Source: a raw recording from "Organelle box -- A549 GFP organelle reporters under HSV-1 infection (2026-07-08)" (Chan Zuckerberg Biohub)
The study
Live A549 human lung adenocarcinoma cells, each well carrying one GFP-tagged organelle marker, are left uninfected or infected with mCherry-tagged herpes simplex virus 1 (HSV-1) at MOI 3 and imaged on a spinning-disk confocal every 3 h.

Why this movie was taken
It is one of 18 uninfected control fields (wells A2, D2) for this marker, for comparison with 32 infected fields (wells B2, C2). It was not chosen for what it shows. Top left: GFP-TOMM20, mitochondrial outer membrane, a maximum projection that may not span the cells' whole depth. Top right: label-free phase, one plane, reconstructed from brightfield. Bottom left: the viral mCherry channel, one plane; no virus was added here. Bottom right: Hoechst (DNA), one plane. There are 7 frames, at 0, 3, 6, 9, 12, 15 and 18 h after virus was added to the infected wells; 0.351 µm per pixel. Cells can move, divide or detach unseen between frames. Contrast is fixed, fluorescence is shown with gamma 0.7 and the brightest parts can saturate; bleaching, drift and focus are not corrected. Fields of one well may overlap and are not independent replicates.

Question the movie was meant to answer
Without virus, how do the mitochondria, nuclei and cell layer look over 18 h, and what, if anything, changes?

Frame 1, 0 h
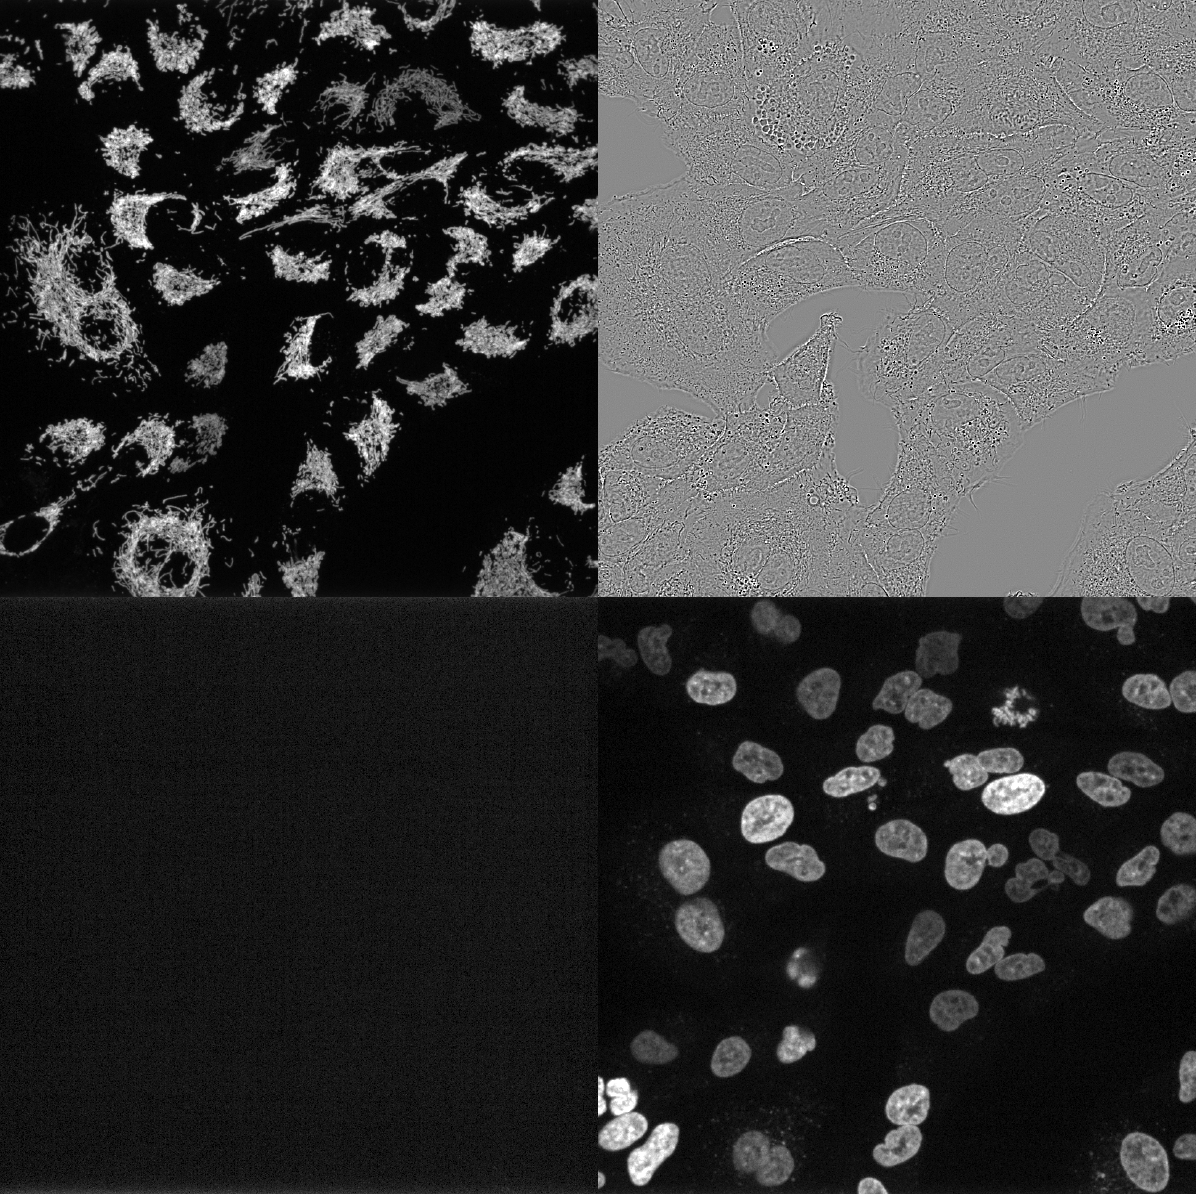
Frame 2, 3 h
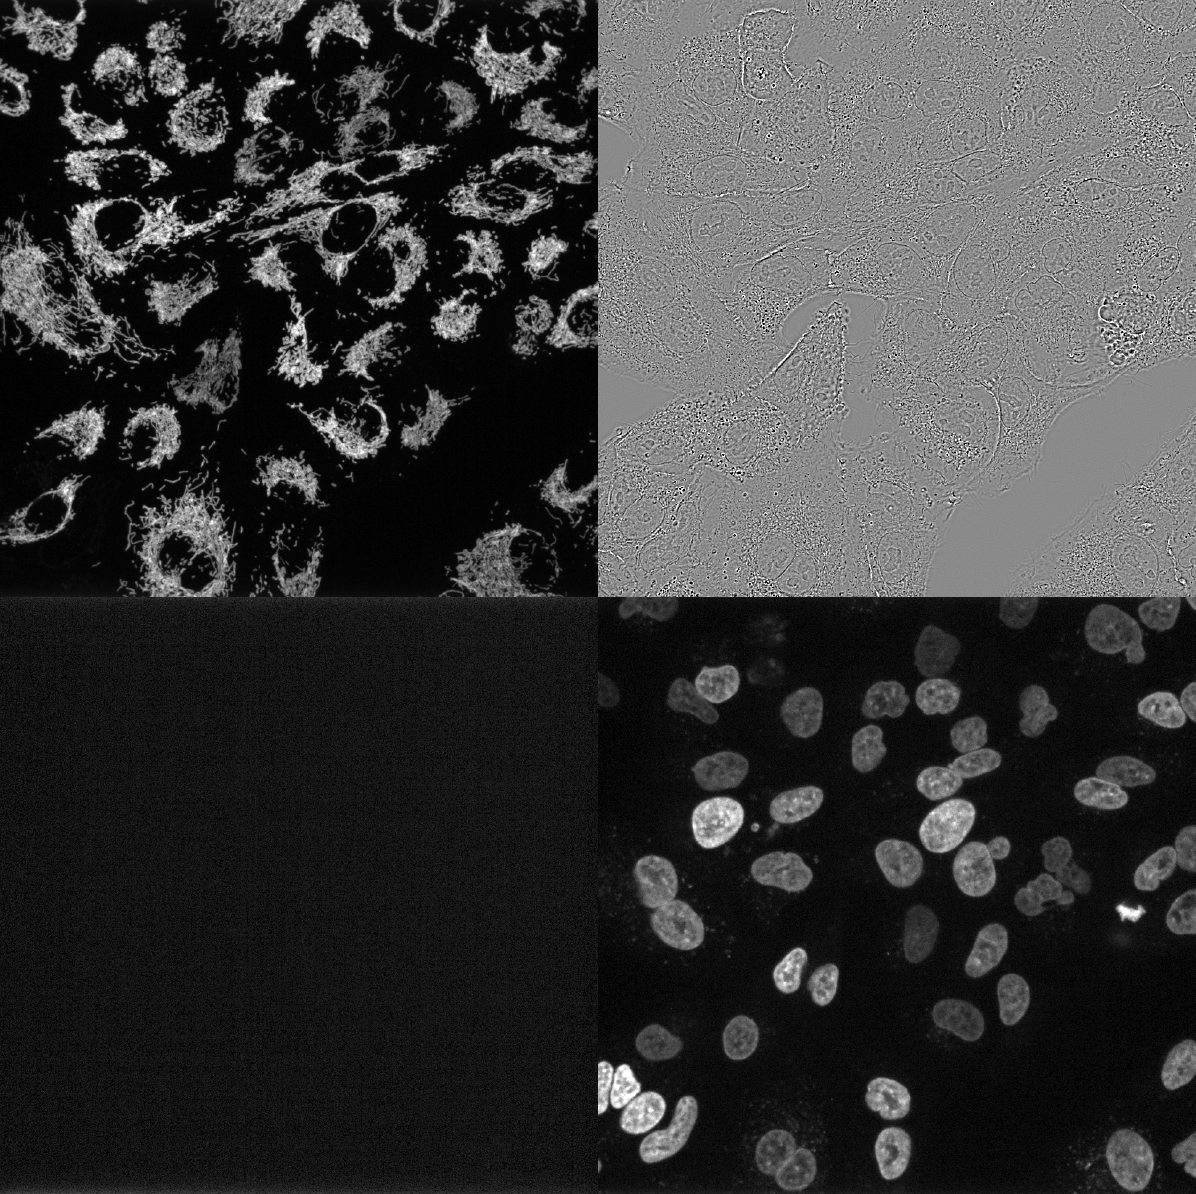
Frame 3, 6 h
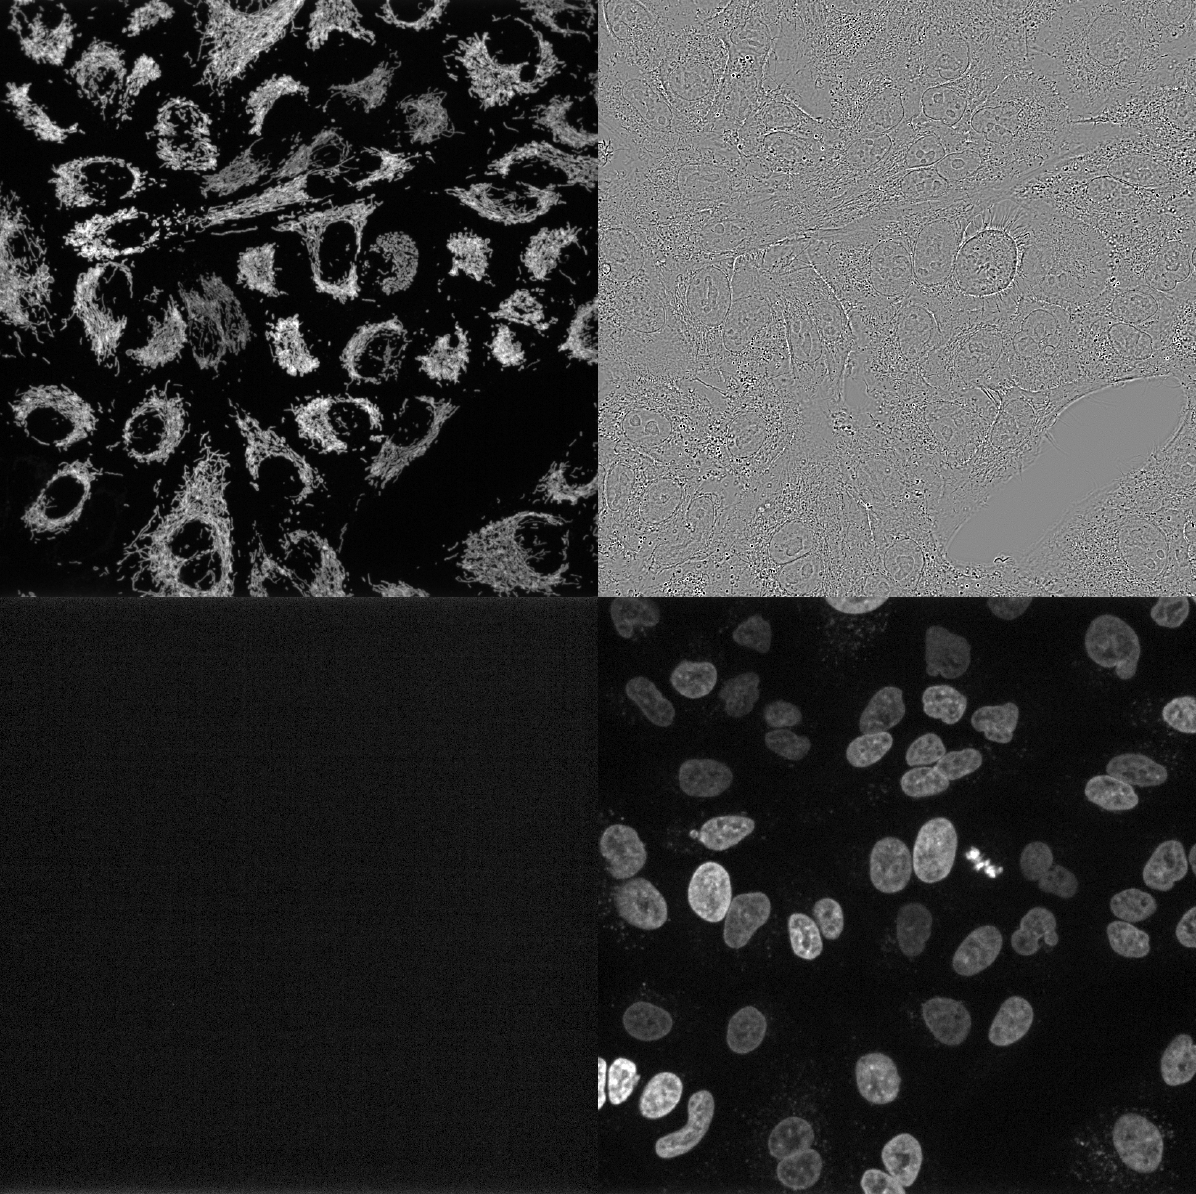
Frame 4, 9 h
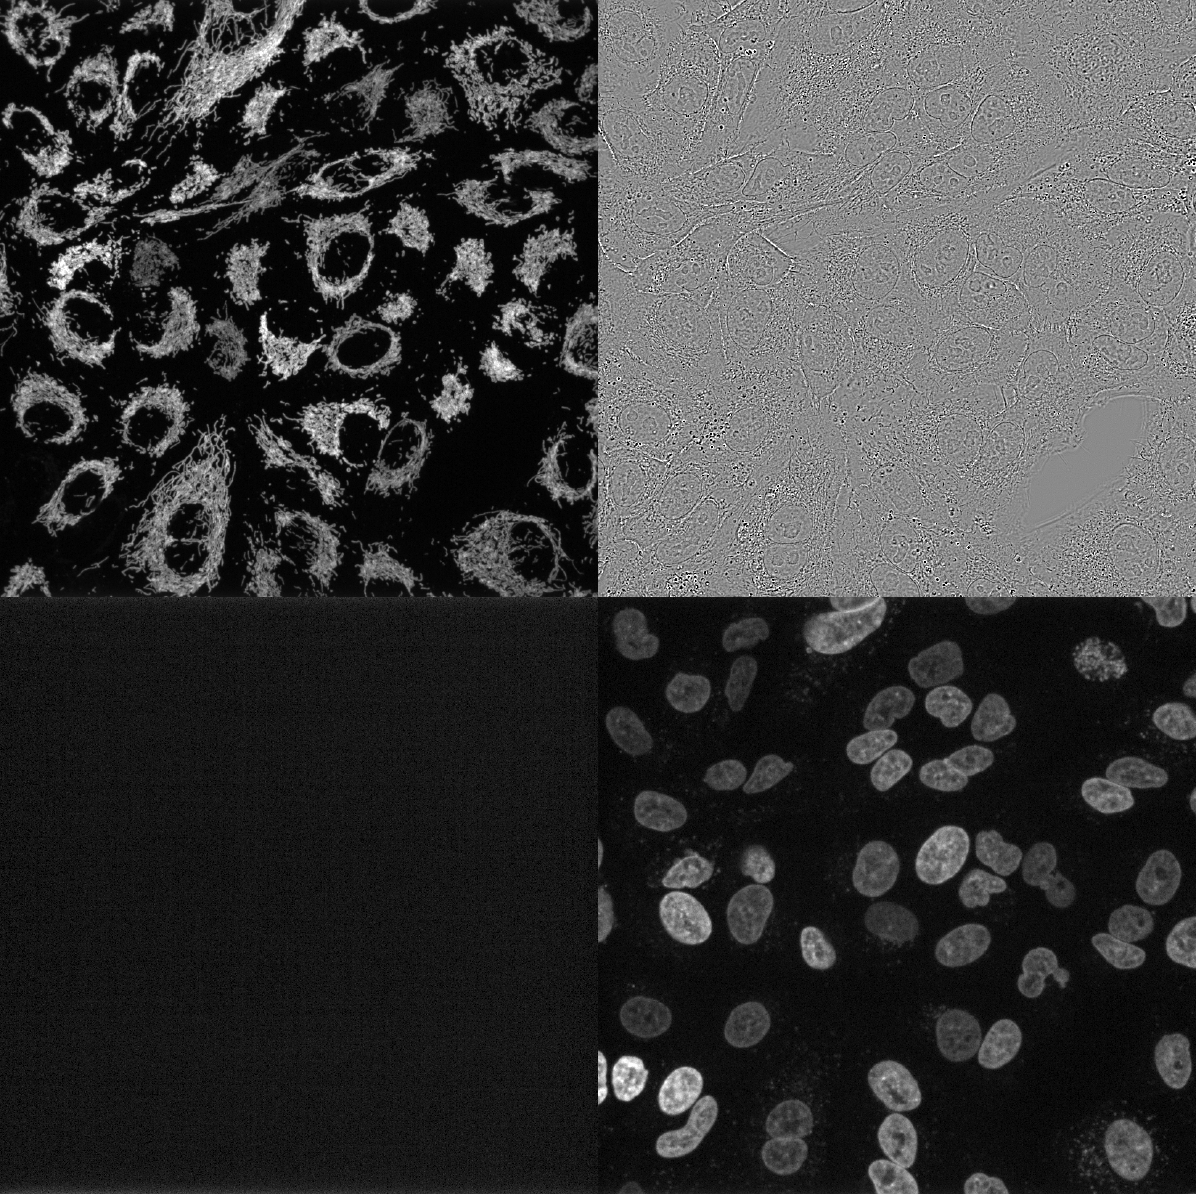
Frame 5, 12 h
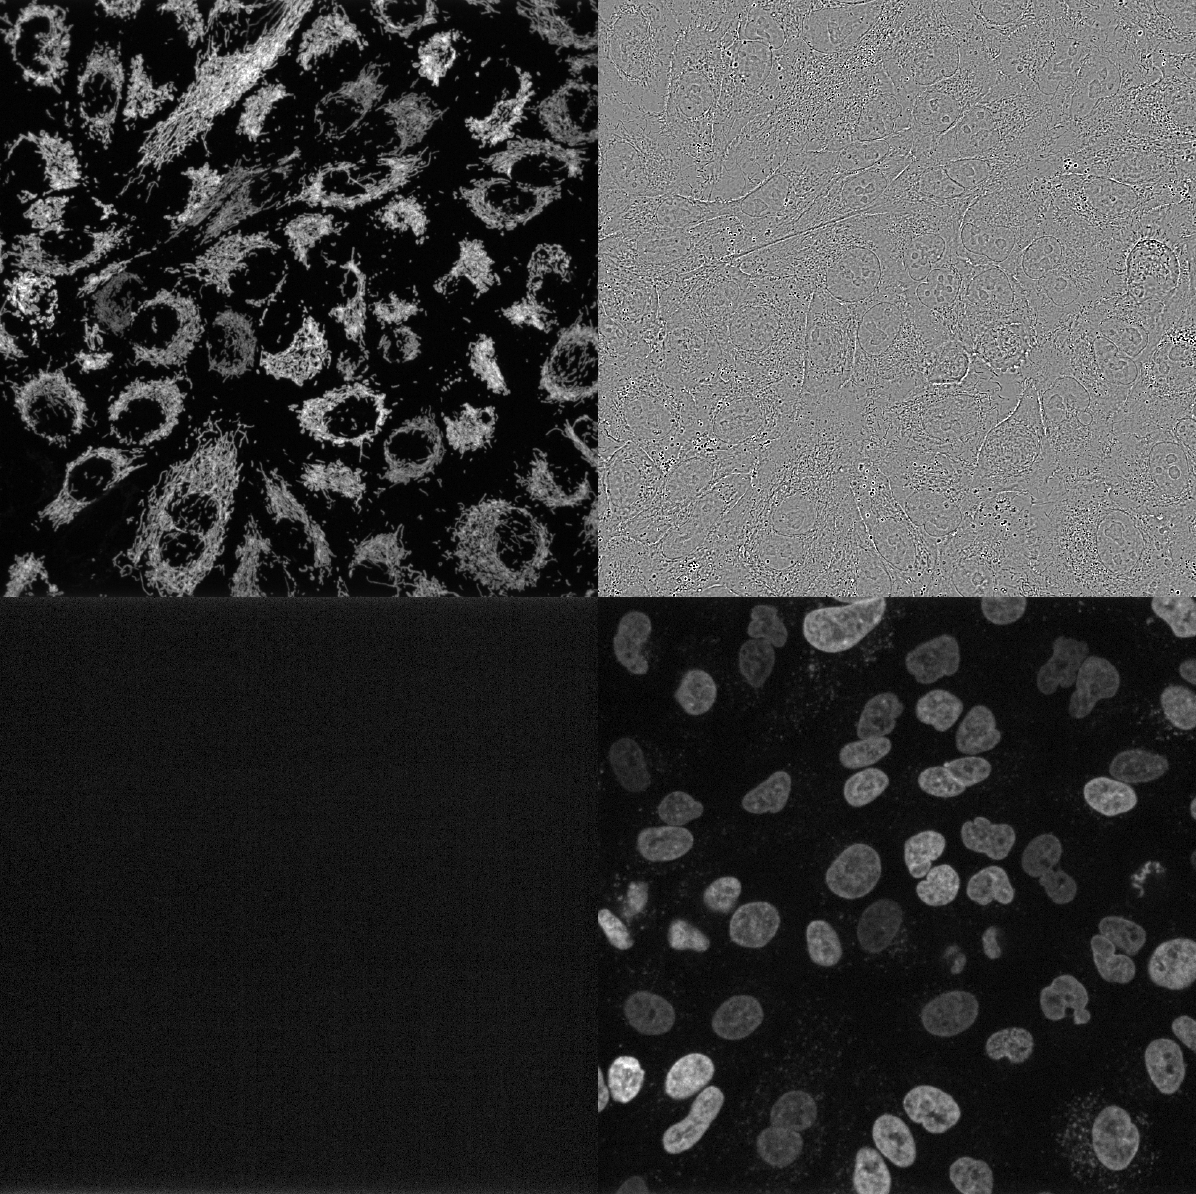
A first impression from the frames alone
Extranuclear Hoechst-positive specks become denser over 18 h in uninfected cells. Seen: large cells carry fine Hoechst-positive points around their nuclei, and these are easier to find late although nuclear Hoechst fades. Earlier measurement recorded in the notes: detected specks became about three times denser by 18 h, rose in two other uninfected fields, and were absent over bare substrate. GFP-TOMM20 was not clearly brighter at the specks. Inference: the cells may be loading dye into lysosomes, or the culture may carry mycoplasma. Mitochondrial nucleoids or chromatin fragments are less supported but not excluded, because TOMM20 is a projection and Hoechst is one plane. The opposite trends of specks and nuclei argue against simple bleaching. The rise matters because it could be mistaken for cytoplasmic DNA or viral replication signal in infected wells.

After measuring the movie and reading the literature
DNA dye specks build up outside nuclei
In uninfected lung cancer cells imaged for 18 hours with a blue DNA dye, small blue specks around the nuclei become about two to five times denser in all four fields checked; what they are was not tested, but dye collecting in vesicles such as lysosomes is the likeliest reason.

What the specks are, and why they accumulate, is untested: no lysosome marker, unstained field, DNase treatment or mycoplasma PCR exists in this archive. What is seen is the rise itself. In the main uninfected field Hoechst-channel points outside nuclei go from 10.5 to 28.5 per 10^4 pixels of cytoplasm over 18 h while nuclear Hoechst falls. Density rises in 4 of 4 uninfected fields from two wells. Around nuclei, in a ring that ignores GFP, 34 of 127 nuclear objects have three or more specks at 0 h and 99 of 166 at 18 h. These are not independent replicates.

The rise is unlikely to be an imaging product. The Hoechst panel is one plane, so projection does not create the specks; gamma was reversed; nuclear edges do not sharpen; and injected specks are recovered slightly less well late. A single plane can still miss or gain specks as cells change height. In A_2_2 the rise is confined to dim specks. Apparent bare substrate also gains specks late where little of it is left, but not in A_2_4.

The first description needs narrowing. Specks are not special to large flat cells. Of the two named cells, the binucleate one ends highest (x1.5) while the lower-right one peaks at 12 h and falls. In the two infected fields density per area rises but density per remaining nucleus does not, so infected cells cannot be judged.

Late specks are not enriched on mitochondria: in 4 of 4 control fields local GFP contrast at specks is lower than nearby, and pooled it is -0.09 against +0.07, where points placed on mitochondria score above 1. The effect is small and not significant in the main field alone, and GFP is a projection, which could dilute a true association. In one field specks at 0 h did sit on brighter GFP.

The best account, inferred at about 60%, is gradual trapping of the dye in lysosome-like or lamellar vesicles. Hoechst 33342 is a weak base that fluoresces in membranes, and weak bases gather in lysosomes of A549-derived cells. Doubly protonated Hoechst is dim, which counts against a simple acid lumen. Mycoplasma remains possible, though it is described as mainly on the cell surface. A faint red excess keeps autofluorescence open.

The record has no paper and does not mention specks. The nearest paper opened, PMC4359223, shows weak-base trapping and increased lysosome number with drugs; only the Hoechst time course is left as new, and it is probably ordinary dye behaviour. Practically, extranuclear Hoechst points need time-matched uninfected controls before being called cytoplasmic or viral DNA.

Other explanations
Mycoplasma, about 12%. For: small Hoechst points increasing with time in both control wells. Against: perinuclear clustering, 25 of 166 nuclear objects still with none at 18 h, and clean substrate in A_2_4; PMC12270630 describes it as mainly extracellular at the plasma membrane. PCR cannot be run here.
Mitochondrial nucleoids, about 6% for most late specks. Against: no enrichment on TOMM20 at 18 h in 4 of 4 control fields, with a working positive control. For: early association in D_2_3 and a weak pooled one at 0 h (0.12±0.05 against 0.01±0.02). The GFP projection against a single Hoechst plane weakens this test, and the positive control was placed on the projection itself, so it does not model that mismatch.
Engulfed DNA or chromatin fragments, about 10%. For: dead debris is present. Against: small uniform specks around many cells. Not tested directly.
Autofluorescence (lipofuscin, lysosomal), about 10%. For: a faint mCherry-channel excess at specks (0.105±0.021 against -0.039±0.004, about 1% of Hoechst amplitude). Bleed-through and broad emission cannot be separated, and no unstained field exists.
Focus, bleaching, scaling or noise, about 2%: checks.

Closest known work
Nearest opened: PMC4359223 (passages): weak-base drugs gather in lysosomes, shown in A549/K1.5 cells, and weak bases raise lysosome number. Same: a rising number of vesicles that trap a weak base. Different: drugs with LysoTracker; Hoechst used only as nuclear stain. Left as new: only the 18 h time course of Hoechst specks in uninfected A549, identity untested.
PMC12270630 (opened at passages): extranuclear Hoechst spots as mycoplasma, with host cytoplasmic DNA as false positive; no time course.
PMC7674423 (opened at passages): Hoechst 33342 protonation and membrane fluorescence, in bacteria and liposomes.
PMC6756094 (opened at passages): palbociclib trapped in acidic vesicles of live cells.
PMC11468280, PMC6123973, PMC3599614 (opened at keywords only): Hoechst in live imaging; no report of such specks in the passages returned.
PMC6143240 (opened at passages): nucleoids labelled with SYBR Gold, not Hoechst.
PMC5085087 (opened at passages): multilamellar bodies in A549 over days to weeks.

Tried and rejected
Focus and detection gain: rejected.
Growth of the GFP mask as the cause: rejected; a GFP-independent ring gives the same rise.
Colocalisation with mitochondria: not found for late specks, within the projection limit. An earlier distance-matched version gave mixed signs.
Limited to large cells: not supported.
Dependence on nuclear brightness: inconsistent; p<0.05 mainly in A_2_4 at 6, 12, 9 and 15 h and in A_2_2 at 6 h.
Phase signature: none in averaged patches, but no positive control, so it does not count.
Dye moving from nuclei as the cause of nuclear fading: amount too small in the one plane seen.
Infection effect: per-area and per-nucleus measures disagree; cannot tell.

